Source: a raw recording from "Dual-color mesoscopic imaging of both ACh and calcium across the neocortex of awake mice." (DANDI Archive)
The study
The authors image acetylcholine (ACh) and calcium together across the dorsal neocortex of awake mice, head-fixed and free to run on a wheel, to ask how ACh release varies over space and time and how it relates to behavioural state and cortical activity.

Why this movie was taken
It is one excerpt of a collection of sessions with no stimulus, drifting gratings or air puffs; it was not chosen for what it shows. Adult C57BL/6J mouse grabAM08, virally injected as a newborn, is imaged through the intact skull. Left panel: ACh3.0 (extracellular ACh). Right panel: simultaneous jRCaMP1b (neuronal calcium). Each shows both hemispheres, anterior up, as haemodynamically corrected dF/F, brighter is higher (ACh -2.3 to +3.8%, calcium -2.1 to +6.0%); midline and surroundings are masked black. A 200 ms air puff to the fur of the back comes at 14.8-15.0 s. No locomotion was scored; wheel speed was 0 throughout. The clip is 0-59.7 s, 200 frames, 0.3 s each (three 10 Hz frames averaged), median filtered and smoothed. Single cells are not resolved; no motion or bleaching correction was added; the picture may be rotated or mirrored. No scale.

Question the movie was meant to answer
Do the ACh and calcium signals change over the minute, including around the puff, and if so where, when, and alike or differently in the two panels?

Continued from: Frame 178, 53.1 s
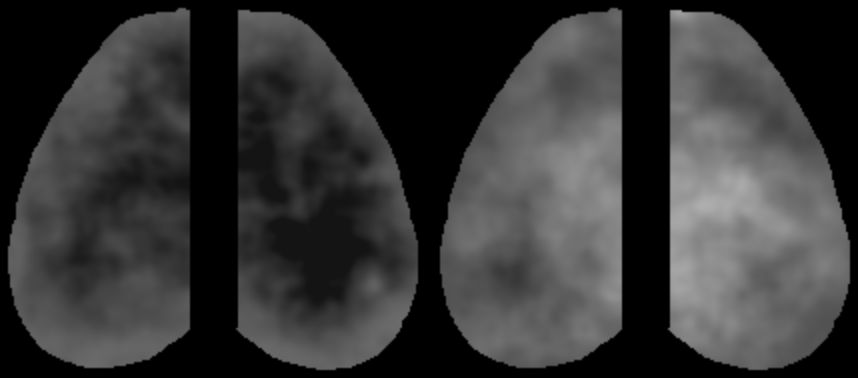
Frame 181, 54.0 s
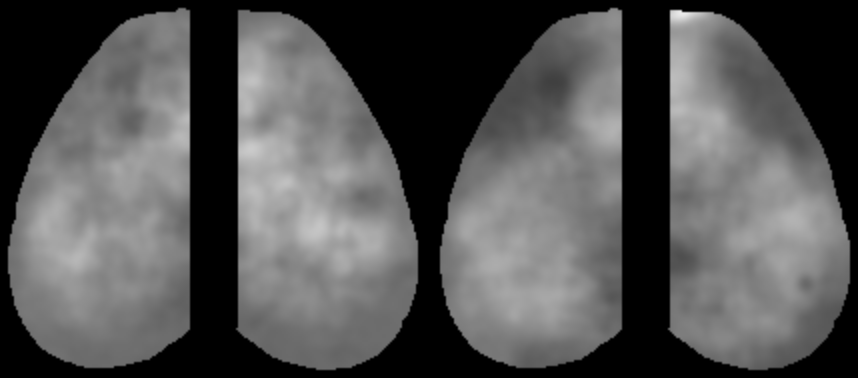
Cholinergic axons probably go from near silence to a strong, bilateral release in under a second, with no stimulus or running. ACh begins climbing from its floor by 53.4 s, is fairly even by 53.7 s, then jumps by 54.0 s through somatosensory-parietal and medial frontal cortex. The last step, about 1.2% dF/F, is as steep as the one at the puff. Far posterior cortex again changes little. If the preceding low was drowsiness, this could be a brief arousal. Such rapid recovery makes slow blood flow a weaker explanation for the one-sided low at 53.1 s, although a sudden movement could still contaminate both signals.

Calcium takes two steps. Activity first gathers beside the midline, from medial motor to parietal cortex, at 53.4 s, then falls widely by 53.7 s. As ACh jumps, it returns in medial frontal, parietal and lateral cortex, with frontolateral cortex low. This resembles the earlier paired states, but probable retrosplenial cortex now lags behind its neighbours, so the same cholinergic map accompanies a different firing pattern.

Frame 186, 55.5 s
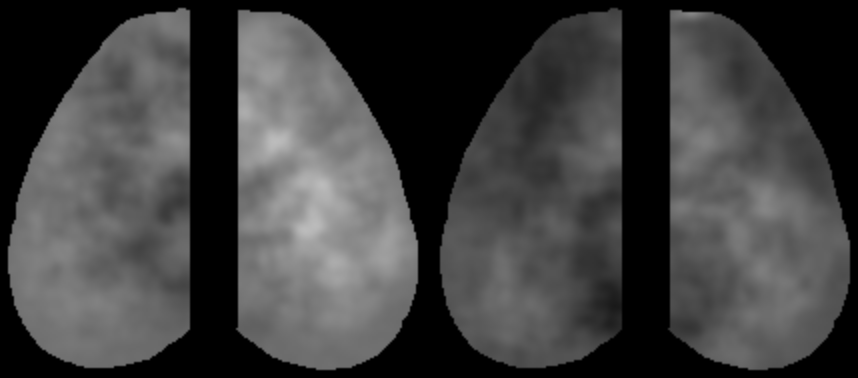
Cortical firing collapses within 0.3 s of the ACh surge, while cholinergic tone outlasts it and becomes lopsided. Calcium drops across both hemispheres by 54.3 s and stays mostly low through 55.2 s, deepest in probable retrosplenial cortex, where the low already present at 54.0 s deepens and spreads on both sides. One small posterolateral patch, probably parietal or visual, stays active in a single hemisphere until 54.9 s, then fades. By 55.5 s calcium partly recovers, mainly in the other hemisphere.

ACh strengthens slightly at 54.3 s, then subsides in one hemisphere, where only a medial frontal patch lingers to 55.2 s. The opposite hemisphere stays high in somatosensory-parietal cortex through 55.5 s. Other work shows that basal forebrain axons project mainly within their own hemisphere, so sustained release could differ between sides; uneven sensor expression or residual blood signal could also contribute. As at 38.1 s, raised ACh does not sustain a calcium bout.

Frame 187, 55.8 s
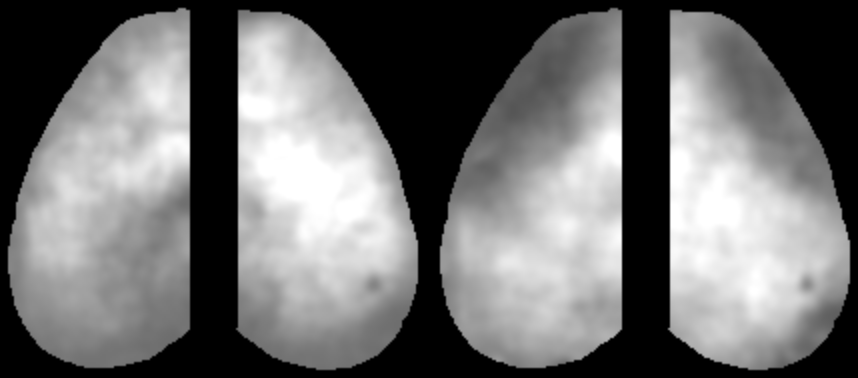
Cholinergic axons and cortical neurons are probably recruited together in an event that nearly matches the puff response, 41 s after the puff and without running. Within 0.3 s, mean ACh rises by about 1.5% dF/F, the largest single step so far, reaching the top of its range through somatosensory-parietal and medial frontal cortex on the side that had stayed high. The other side now joins, mainly in medial frontal, central and lateral cortex, while its medial parietal cortex lags; far posterior cortex again responds least. The lopsidedness at 55.5 s therefore reflected unequal decay or release, not a side unable to respond.

Calcium climbs from medial motor through parietal, retrosplenial and probable visual cortex, leaving frontolateral cortex low. This is the paired map of 2.7, 14.1 and 37.2 s, with the retrosplenial activity that was weak at 54.0 s restored. A shared arousal or facial movement could drive both, but their order is unresolved. A small posterolateral spot, dark in both signals here and at the puff, simply follows its surroundings at about half their amplitude, so it is probably a fixed patch of weak indicator or poor optical access rather than a vascular event.

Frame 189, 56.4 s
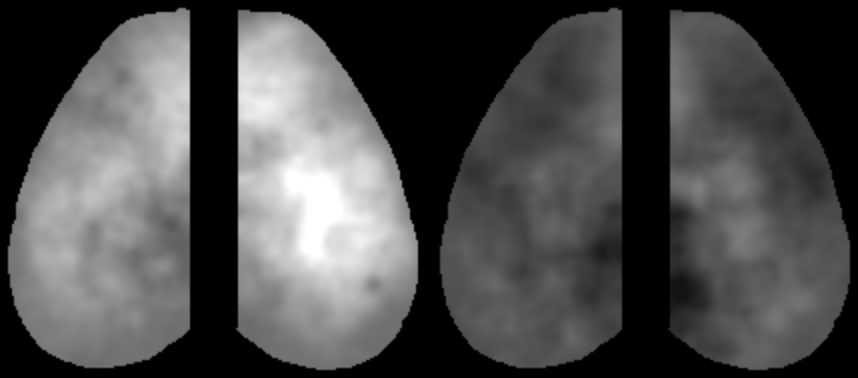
Cortical firing stops almost as soon as the joint event peaks, while extracellular ACh briefly keeps building in one hemisphere. Calcium falls steeply on both sides by 56.1 s, and by 56.4 s nearly all of the cortex is quiet, lowest beside the midline in probable retrosplenial cortex. Firing probably ended at or near the peak as inhibition or waning thalamocortical drive cut the bout short. The drop is fast for jRCaMP1b's slow decay, so movement or residual blood signal may exaggerate it.

ACh at 56.1 s extends its maximum through medial frontal, somatosensory and parietal cortex on the stronger side, then contracts by 56.4 s to a somatosensory-parietal core. The other side stays moderate and eases slightly. Release probably outlasted the firing there, although slow ACh clearance or sensor unbinding could help sustain the core. This repeats the sequence after 54.0 s, including the retrosplenial low and lopsided ACh, so both may be recurring features of how these events end.

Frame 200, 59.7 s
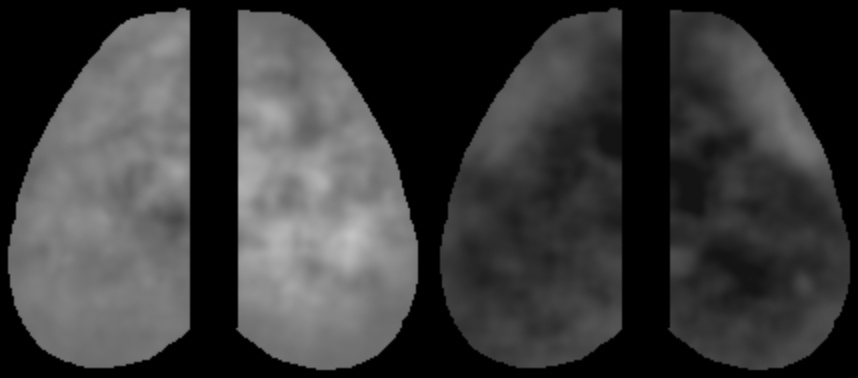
The cortex stays in a prolonged low-firing phase after the joint event, while cholinergic tone decays slowly, returns clearly and wanes again. The two hemispheres part company: ACh falls to near baseline on one side by 57.9 s, but on the other a somatosensory-parietal core weakens only gradually and is still raised at 58.2 s. Clearance by acetylcholinesterase with waning release would explain the decline, and unequal release or sensor gain the asymmetry. ACh then climbs in both hemispheres at 58.8-59.1 s, to about 1.1% dF/F on average, again more on the stronger side, before falling by 59.7 s. Calcium rises in the same step, mainly in posterior and medial posterior cortex, but only from its 58.5 s low to just below baseline. So as at 43.5 s, strong ACh release need not recruit strong firing.

By 59.7 s calcium is very low from medial frontal to parietal cortex, while frontolateral cortex sits near baseline on both sides and so stands out. This reverses the paired map and resembles 29.4 s, perhaps because orofacial motor circuits quieten less or restart first. The recorded pupil has re-dilated to about twice its session median, so this quiet is not drowsiness; cholinergic tone here goes with arousal better than firing does. Over the minute, the puff evoked a brief calcium burst and probably a longer ACh rise, but spontaneous events approached both in size.

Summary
In this still, awake mouse, cholinergic axons modulate a cortex whose neurons fire in brief, widespread bouts; ACh3.0 and jRCaMP1b show the two only loosely coupled. ACh repeatedly rose through somatosensory-parietal and medial frontal cortex (2.7, 6.9, 14.1, 21.9, 25.2-27.0, 33.0, 37.2, 43.5, 54.0, 55.8 and 58.8 s), then usually subsided within seconds, probably as release waned and acetylcholinesterase cleared it. Far posterior cortex changed least. Calcium moved faster among frontolateral, lateral, midline and posterior networks.

The puff coincided with a bilateral calcium burst at 15.0 s, probably touch input spreading through thalamocortical and cortical circuits. Calcium fell to about a third of its peak by 15.9 s and to baseline by 16.8 s. ACh, already raised at 14.1 s, made a second and larger jump at 15.0 s and declined unevenly until 19.8 s.

Most ACh jumps came with some calcium rise in the same 0.3 s step, of very variable size, but at 43.5 s ACh surged while calcium fell. Conversely, a large calcium bout at 51.9 s came with low ACh, which reached its floor at 52.8-53.1 s. Joint events returned at 54.0 and 55.8 s, and calcium was largely quiet by 59.7 s, with frontolateral cortex near baseline.

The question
The movie answers this largely, for one trial. Both signals clearly change throughout the minute. Around the puff (14.7-16.8 s), calcium jumps across both hemispheres by about 4% dF/F, strongest from medial motor to parietal-retrosplenial cortex; ACh jumps by about 1.2% in the same step, concentrated in somatosensory-parietal and medial frontal cortex, and lasts several seconds longer. Elsewhere they rise together (14.1, 37.2, 55.8 s) or diverge (43.5, 51.9-53.1 s). The whole-cortex averages are only weakly correlated over the minute (r about 0.2).

The calcium burst is probably evoked: it has the highest mean of the minute, follows the puff within one step, and lasts longer than any spontaneous bout. The ACh jump is probably evoked too, on top of the spontaneous rise at 14.1 s, because ACh had levelled off before it. Puff recordings from two other mice show both signals rising within the same 0.3-0.6 s, though one of them began running. Spontaneous events of nearly the same size (55.8 s), unseen facial movement and possible residual blood signal limit what one trial proves.

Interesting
1. ACh follows arousal better than firing does. Averaged over 3 s, ACh tracks the recorded pupil (r about 0.7), including its smallest size at 51-54 s, whereas calcium does not (r about 0). Other work links sustained pupil dilation to cholinergic axon activity (PMC5105162). I am moderately confident; 20 points from one minute are few. Align many minutes to pupil and face video.

2. ACh often outlasts firing: calcium collapsed while ACh stayed raised after 15.0, 37.2, 54.0 and 55.8 s. ACh may help end bouts by recruiting inhibition, or may simply clear slowly. The sequence is fairly certain, its cause is not. Silence cholinergic axons optogenetically while recording interneurons, with a non-binding ACh sensor as control.

3. One hemisphere's parietal ACh swings about 1.7 times as far as the other's, both up (27.0, 56.1 s) and down (53.1 s), while calcium is nearly symmetrical. The same side is larger in two other recordings of this mouse, which favours a fixed difference, such as sensor expression or optical access, over momentary one-sided release. I am fairly confident. Compare expression by histology and image a non-binding sensor.

4. ACh rises recur with medial-posterior calcium and weaker frontolateral cortex (2.7, 14.1, 25.2, 37.2, 55.8 s), but not always. A transient arousal state or facial movement may recruit both. The recurrence is moderately certain, the cause speculative. Stimulate cholinergic axons alone and ask whether the calcium map follows.

